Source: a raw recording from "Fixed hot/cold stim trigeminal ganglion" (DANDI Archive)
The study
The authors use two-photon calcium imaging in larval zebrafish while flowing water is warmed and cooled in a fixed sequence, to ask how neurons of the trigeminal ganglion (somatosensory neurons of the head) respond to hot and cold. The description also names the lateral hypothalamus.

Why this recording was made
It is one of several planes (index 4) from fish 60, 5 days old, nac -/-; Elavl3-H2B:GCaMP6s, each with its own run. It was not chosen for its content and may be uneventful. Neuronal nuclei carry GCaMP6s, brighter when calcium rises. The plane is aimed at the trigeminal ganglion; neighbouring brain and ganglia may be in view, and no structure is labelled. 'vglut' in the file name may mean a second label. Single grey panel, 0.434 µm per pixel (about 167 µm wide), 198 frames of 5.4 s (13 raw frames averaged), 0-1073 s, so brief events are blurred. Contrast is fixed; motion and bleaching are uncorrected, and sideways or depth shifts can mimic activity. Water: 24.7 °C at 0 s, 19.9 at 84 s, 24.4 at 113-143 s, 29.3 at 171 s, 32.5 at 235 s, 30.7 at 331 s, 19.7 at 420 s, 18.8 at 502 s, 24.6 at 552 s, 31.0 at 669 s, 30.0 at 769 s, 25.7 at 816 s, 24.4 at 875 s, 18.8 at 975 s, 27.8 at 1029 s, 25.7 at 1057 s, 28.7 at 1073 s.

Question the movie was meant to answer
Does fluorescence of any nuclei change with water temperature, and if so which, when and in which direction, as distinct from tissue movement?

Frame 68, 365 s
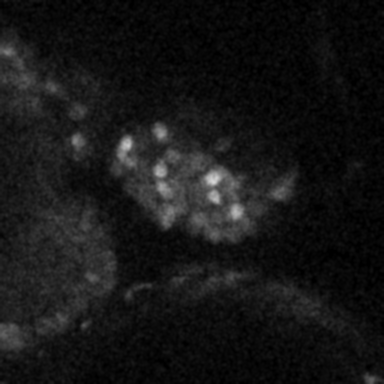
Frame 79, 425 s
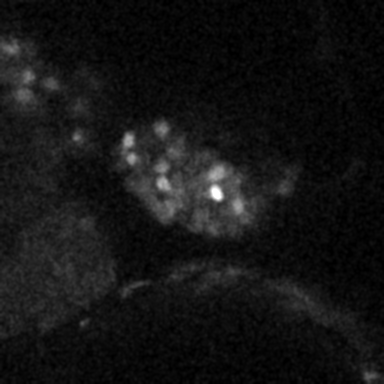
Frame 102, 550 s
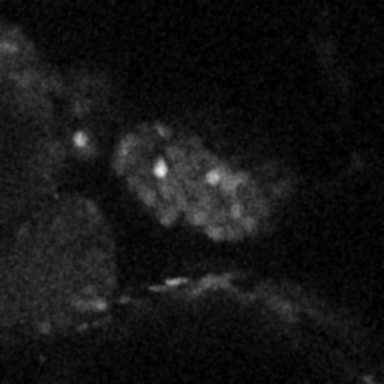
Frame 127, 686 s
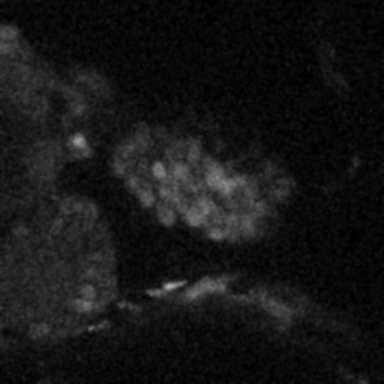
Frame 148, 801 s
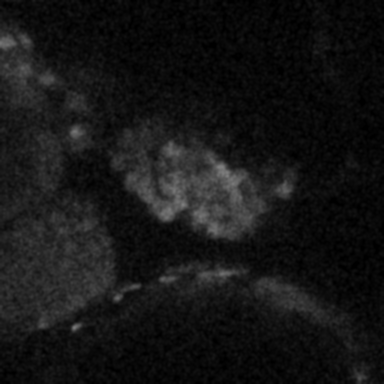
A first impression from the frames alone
Brain regions that burst sink below their earlier level and recover over minutes. The lobe and wall are darker at 398-458 s than before the burst; the notes put this at about 30% below, even compared with a similar depth at 0 s, followed by slow recovery. The hindmost brain, which did not burst, is not depressed. Post-discharge silence would fit, as would recoverable reporter changes such as pH or photophysical effects (inference). The recovery argues against permanent bleaching.

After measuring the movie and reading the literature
Fish brain glow dips after a giant burst
In one young fish, after one huge calcium burst during warming, most brain spots that burst glowed about 15 to 30 percent dimmer than before for several minutes and then recovered; the cause, whether less calcium, acidity or the sensor itself, was not tested.

This is one event in one fish, and the deciding tests of cause (a calcium-independent marker, a pH reporter, electrical recording, evoked responses in the dip) cannot be run on these data.

Brain tissue beside the trigeminal ganglion discharged once, at 261-267 s, in water near 31.5 °C. Rim and wall rose at least eight-fold within one to two frames and decayed over about 80 s. Did the tissue then sink below its starting level?

It did. At about 400-495 s, 79 of 80 lobe blocks and 24 of 25 wall blocks were below 0.9 of their late level at the same temperature; so were 25 of 27 lobe and rim nuclei and 7 of 8 wall nuclei, while three nuclei were brighter. Against frames 1-2, the closest depth view, the regions stood at 0.67-0.72. Late frames returned to 0.98-1.05, so bleaching was not permanent; rim and wall recovered with time constants of 250-275 s.

Three of three sister planes of this fish, without a burst, lacked the dip (regional ratios 0.97-1.02). None of five other movies had such a burst, so the event cannot be repeated here.

Several measurements shrink or complicate the result. Quiet ganglion pixels also fell, to 0.86; dividing by them leaves 52 of 80 lobe and 13 of 25 wall blocks below 0.9. Block-wise regression keeps 75 of 80 lobe blocks but only 15 of 25 wall blocks. The eye-border line dimmed to 0.76, although it fell to 0.80 in a sister plane without any brain dip. The hindmost brain was not clearly spared: 0.985 against late, 0.83 against early frames. Stronger bursts meant deeper dips within lobe and wall (rho -0.50 to -0.63), but the relation reverses in the ganglion (+0.67).

Averaging 13 raw frames blurs brief events but cannot by itself create a dip lasting minutes. Contrast is fixed, clipping affects only the burst peak, and tissue in the dip lies well above the black floor. A single plane can drift in depth, the main processing-related risk, addressed by matching, regression and sister planes.

The best reading is depression after a seizure-like or spreading-depolarization-like discharge. Lower calcium, acidosis and a reversible sensor state remain open; silence, wave spread and a heat trigger are inferences. The nearest paper opened, PMC13550772, reports reduced transients after an hour of drug-induced seizures in the same kind of larva. What is left as new is the absolute fall in resting nuclear fluorescence after one discharge with no drug recorded. The record does not mention it.

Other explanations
Depth or sideways drift, about 7% as the whole cause. For: the eye-border line is also dimmer (0.76), and eye-border matching is only moderate (correlation 0.44-0.57). Against: in one sister plane the line falls just as far (0.80) with no brain dip (lobe median 1.00, 10 of 80 blocks below 0.9); matching and regression leave the dip. It may inflate the wall value.

Global laser or collection drop, about 6%. For: quiet ganglion falls to 0.86, outside the sister range 0.97-1.04. Against: it cannot explain the remaining 12-20% or the within-lobe gradient, and ganglion as a whole is brighter (1.19). The ganglion also burst, so its dip may be real; undecided.

Cold lowering fluorescence, about 2%: late frames at the same temperature and 3 of 3 sister planes lack the dip.

Reversible photophysical dark state, about 11%. For: graded and reversible. Against: such states usually relax faster (established knowledge, untested), and the ganglion does not follow the gradient. Permanent bleaching, under 2%: late levels return to 0.98-1.05.

Swelling or changed scattering: untested, included in the tissue-state reading.

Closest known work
Nearest, opened: PMC13550772, nacre H2B-GCaMP6s larvae at 6 days; after 1 h of PTZ, spontaneous transients and evoked responses fall, spontaneous ones recovering by 75 min. Same: indicator, near age, reversible depression after seizure. Differs: drug, an hour of seizures, transients in dF/F rather than absolute resting level. Left as new: an absolute fall in nuclear fluorescence over minutes after a single discharge with no drug recorded, graded within lobe and wall.

PMC9139036 (opened): PTZ larvae have postictal periods of reduced activity; peaks, not resting level. PMC8047013 (opened): G-CaMP7 mice lose spontaneous calcium activity after spreading depolarization, recovering within 60 min. PMC12540463 (opened): KCl spreading depolarization in isolated zebrafish tectum; cites an in vivo zebrafish study (Terai 2021, not opened, so its content is unchecked). PMC5583756 (opened): calcium wave after cardiac arrest in larvae, with overload and death. PMC5430878 (opened): acidosis with spreading depolarization, rat. PMC7815594 (opened): below-baseline GCaMP signals in zebrafish read as inhibition. PMC6424556 (opened): PTZ seizures with field potentials. PMC6899022 (opened): light-triggered burst in gabrg2 larvae, returning to basal level. PMC10809036 (opened): mouse seizures with terminal spreading wave. Only passages around search words were read; none reported this dip.

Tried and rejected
Exponential fits for lobe core, whole lobe and wall core did not constrain a time constant. A transient count for silence found almost none in lobe or wall at any time but did find them in the ganglion: uninformative. Hindmost brain rejected as an unaffected control. Ganglion mean rejected as reference because it was active; quiet pixels used, but they may also be affected. Eye-border line rejected as a lone depth marker: it fell to 0.80 in a sister plane without a brain dip. The whole-brain block correlation (rho -0.47) mixes regions and has overstated p values, so it was replaced by within-region tests with torus shifts.

